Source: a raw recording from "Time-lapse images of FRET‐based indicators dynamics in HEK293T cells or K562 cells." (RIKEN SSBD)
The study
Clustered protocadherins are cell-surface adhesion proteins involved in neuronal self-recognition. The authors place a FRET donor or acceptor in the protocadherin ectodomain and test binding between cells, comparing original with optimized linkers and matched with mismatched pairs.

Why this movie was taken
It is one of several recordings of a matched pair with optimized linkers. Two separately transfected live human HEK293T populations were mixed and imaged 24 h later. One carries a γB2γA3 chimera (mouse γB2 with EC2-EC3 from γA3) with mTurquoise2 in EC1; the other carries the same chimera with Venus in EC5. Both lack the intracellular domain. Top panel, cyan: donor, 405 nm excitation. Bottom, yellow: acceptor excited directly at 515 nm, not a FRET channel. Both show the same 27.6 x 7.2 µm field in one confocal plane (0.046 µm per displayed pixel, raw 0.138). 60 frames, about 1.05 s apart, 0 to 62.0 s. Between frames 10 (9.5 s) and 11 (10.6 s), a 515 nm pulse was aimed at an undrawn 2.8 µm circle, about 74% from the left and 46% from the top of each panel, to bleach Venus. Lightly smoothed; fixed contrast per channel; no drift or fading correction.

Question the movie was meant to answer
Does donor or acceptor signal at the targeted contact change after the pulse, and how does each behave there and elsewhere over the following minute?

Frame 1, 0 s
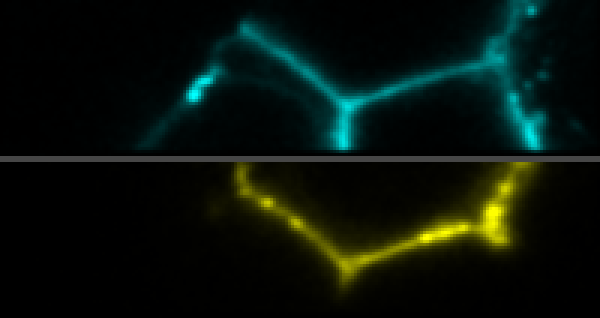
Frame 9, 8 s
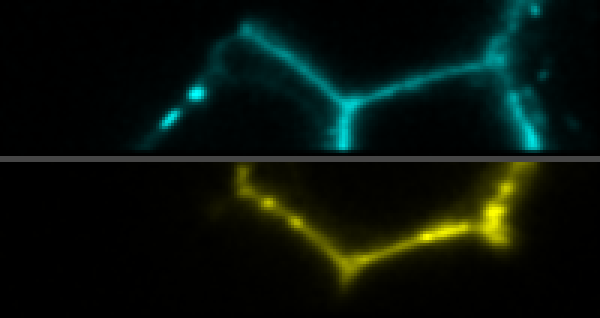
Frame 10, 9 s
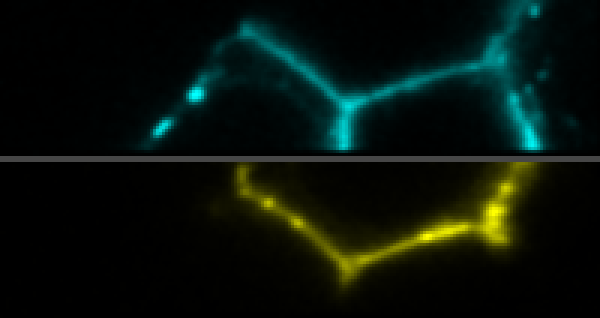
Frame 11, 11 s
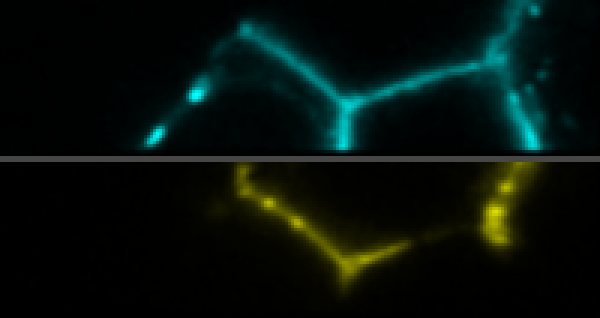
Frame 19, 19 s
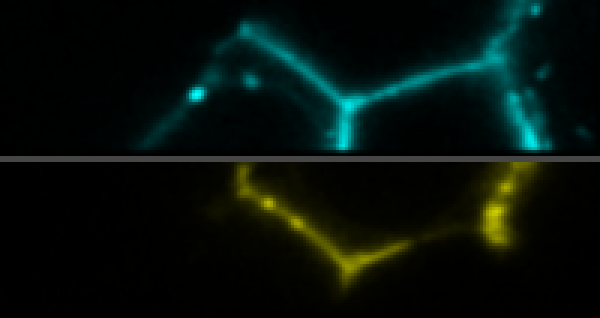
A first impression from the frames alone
Venus forms long-lived patches that donor does not mirror, even after quenching is removed. Seen: Venus patches stand out before the pulse and the unbleached ones keep their place for a minute, while donor along the same membrane is modest and smooth. After Venus is removed from one patch, donor there brightens but does not reveal a matching patch. Known: extended zipper-like arrays of 1:1 trans pairs should enrich both partners. Inference: the excess Venus is not paired 1:1 with donor, so it may be a same-cell assembly, folded Venus-cell membrane or uneven delivery. This separates visible clustering from matched adhesion.

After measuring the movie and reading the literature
Bright Venus patches lack matching donor patches
At one contact between two cells carrying the same adhesion protein, one cell's label sits in a few bright, stationary patches that the other cell's label does not match; the cause is untested, and a fold in that cell's membrane or uneven protein density is more likely than a special adhesion cluster.

The cause of these patches is untested: it needs a membrane dye, a z-stack, calibrated molecule numbers or a cis mutant, none available here. One control that could be run, whether Venus position shifts column by column with Venus excess, came out against a simple fold reading.

When two cells stick together through a protein that binds its own kind, a region rich in that protein on one cell might be expected to be rich on the other. In this movie three Venus patches break that expectation. Two on the left limb stand at about 1.6 and 1.5 times their neighbours and keep their place for a minute while donor varies by only 4%. The third, in the targeted stretch, is about 1.8 times the flank. The fourth named site, the right cluster, is a multicellular junction with raised donor and clipped Venus and should be dropped.

Only one patch was put to the test. Removing about 90% of its Venus raised donor by about 16%, so some donor there was within FRET range of Venus. No matching donor patch appeared: dequenched donor (547-564) stayed below the neighbouring, still quenched donor (about 610). FRET efficiency showed no clear dependence on local Venus. So in 1 of 1 bleached patch the extra Venus was not matched by extra donor. For the other two this is inference.

Where does the extra Venus lie? In 3 of 6 patches across two movies its profile is displaced by at least about 0.12 µm towards the Venus cell while donor hardly moves, and the bleached patch is wider in Venus only. That fits a fold or compartment behind the contact. But the other 3 of 6 show little or inconsistent displacement, the shifts are below optical resolution, and the column-by-column link is not significant. I put a fold at about 40%, uneven density in a flat membrane at 35%, and same-cell assembly at about 13%.

The pattern is not general. It is in 1 of 5 other movies opened, thus 2 of 4 matched-chimera movies. One other matched contact is smooth and one has shared structure; γB2-γB2 shows no significant relation; the mismatched contact has clumps in donor instead. Clipping lowers peaks and so did not create the patches; drift is small; smoothing treats both channels alike; a single plane could make a tilted membrane look bright.

The source paper averages donor over the whole circle and I found no mention of patches in its text; figures and supplement could not be seen. The nearest opened result is immobile, non-adhesive E-cadherin at junctions; what is left as new is one two-colour example in a protocadherin chimera. The lesson is modest: Venus brightness at such a contact does not by itself measure trans binding.

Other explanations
Uneven surface density of Venus protein in one flat membrane (delivery history or cortical trapping), about 35%. For: 3 of 6 patches show little displacement; patches are static; bleached Venus does not recover (112 to 118 over about 40 s). Against: displaced excess in 3 of 6.
Same-cell (cis) assembly of unpaired chimera, about 13%. For: static, not 1:1 with donor; Venus is monomeric A206K, so fluorophore dimerisation is unlikely. Against: absent from 2 of 4 matched-chimera movies; nothing here separates it from uneven density.
Matched trans patches hidden by quenching or stoichiometry, about 8%. Against: the 1 bleached patch dips in donor; hiding a 1.6x donor patch would need local E near 0.47 (my arithmetic), versus 0.12-0.22 measured. Not excluded for the unbleached patches.
Imaging artefact, about 4%. Clipping can only lower Venus peaks; drift is too small; the display's smoothing acts on both channels alike. A single confocal plane could turn a tilted or folded membrane into a bright patch, which is counted under the leading reading.

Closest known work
PMC4728362 (passages opened), nearest: E-cadherin at junctions includes immobile, non-adhesive protein, up to half of the immobile pool. Same: stationary adhesion protein apparently not engaged in trans. Differs: E-cadherin, FRAP and mutants, no two-colour comparison of partners. Left as new: only the side-by-side profile for a tail-less γ-protocadherin chimera in 2 movies.
PMC11830823 (passages opened): γB4 lacking its intracellular domain accumulates at HEK293 contacts in an ordered zigzag. Differs: electron tomography, one tag, no partner ratio.
PMC8593154 (opened): source paper; circle-averaged FRET only.
PMC10024700 (not opened, abstract only): lateral clustering of cadherin-23 without specific cis dimers.
PMC12157453 (not opened, abstract only): surface delivery differs among protocadherin isoforms; not local patches.

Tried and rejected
Hidden donor patch unmasked by bleaching: not seen, donor dips. Positive control: the same measurement finds shared donor/Venus structure in other3 (r = 0.62). Donor flatness as noise: rejected by split-half 0.94-0.98 in the main movie. Drift: too small. Higher FRET at the patch's left edge: rejected, donor there was rising before the pulse. Right cluster: set aside for geometry and clipping. My first draft rated the fold at 55%; an added control, correlating offset with Venus excess along each contact, gave no significant link in any patch-bearing segment, so it was lowered to 40%. In two movies without clear patches (other2, other3) the same correlation was positive (0% and 15% of shifts as extreme); other2's Venus cell lies below, so its sign is also towards the Venus cell, but there cytoplasmic Venus could cause it. Searches found nothing on one-sided protocadherin patches.

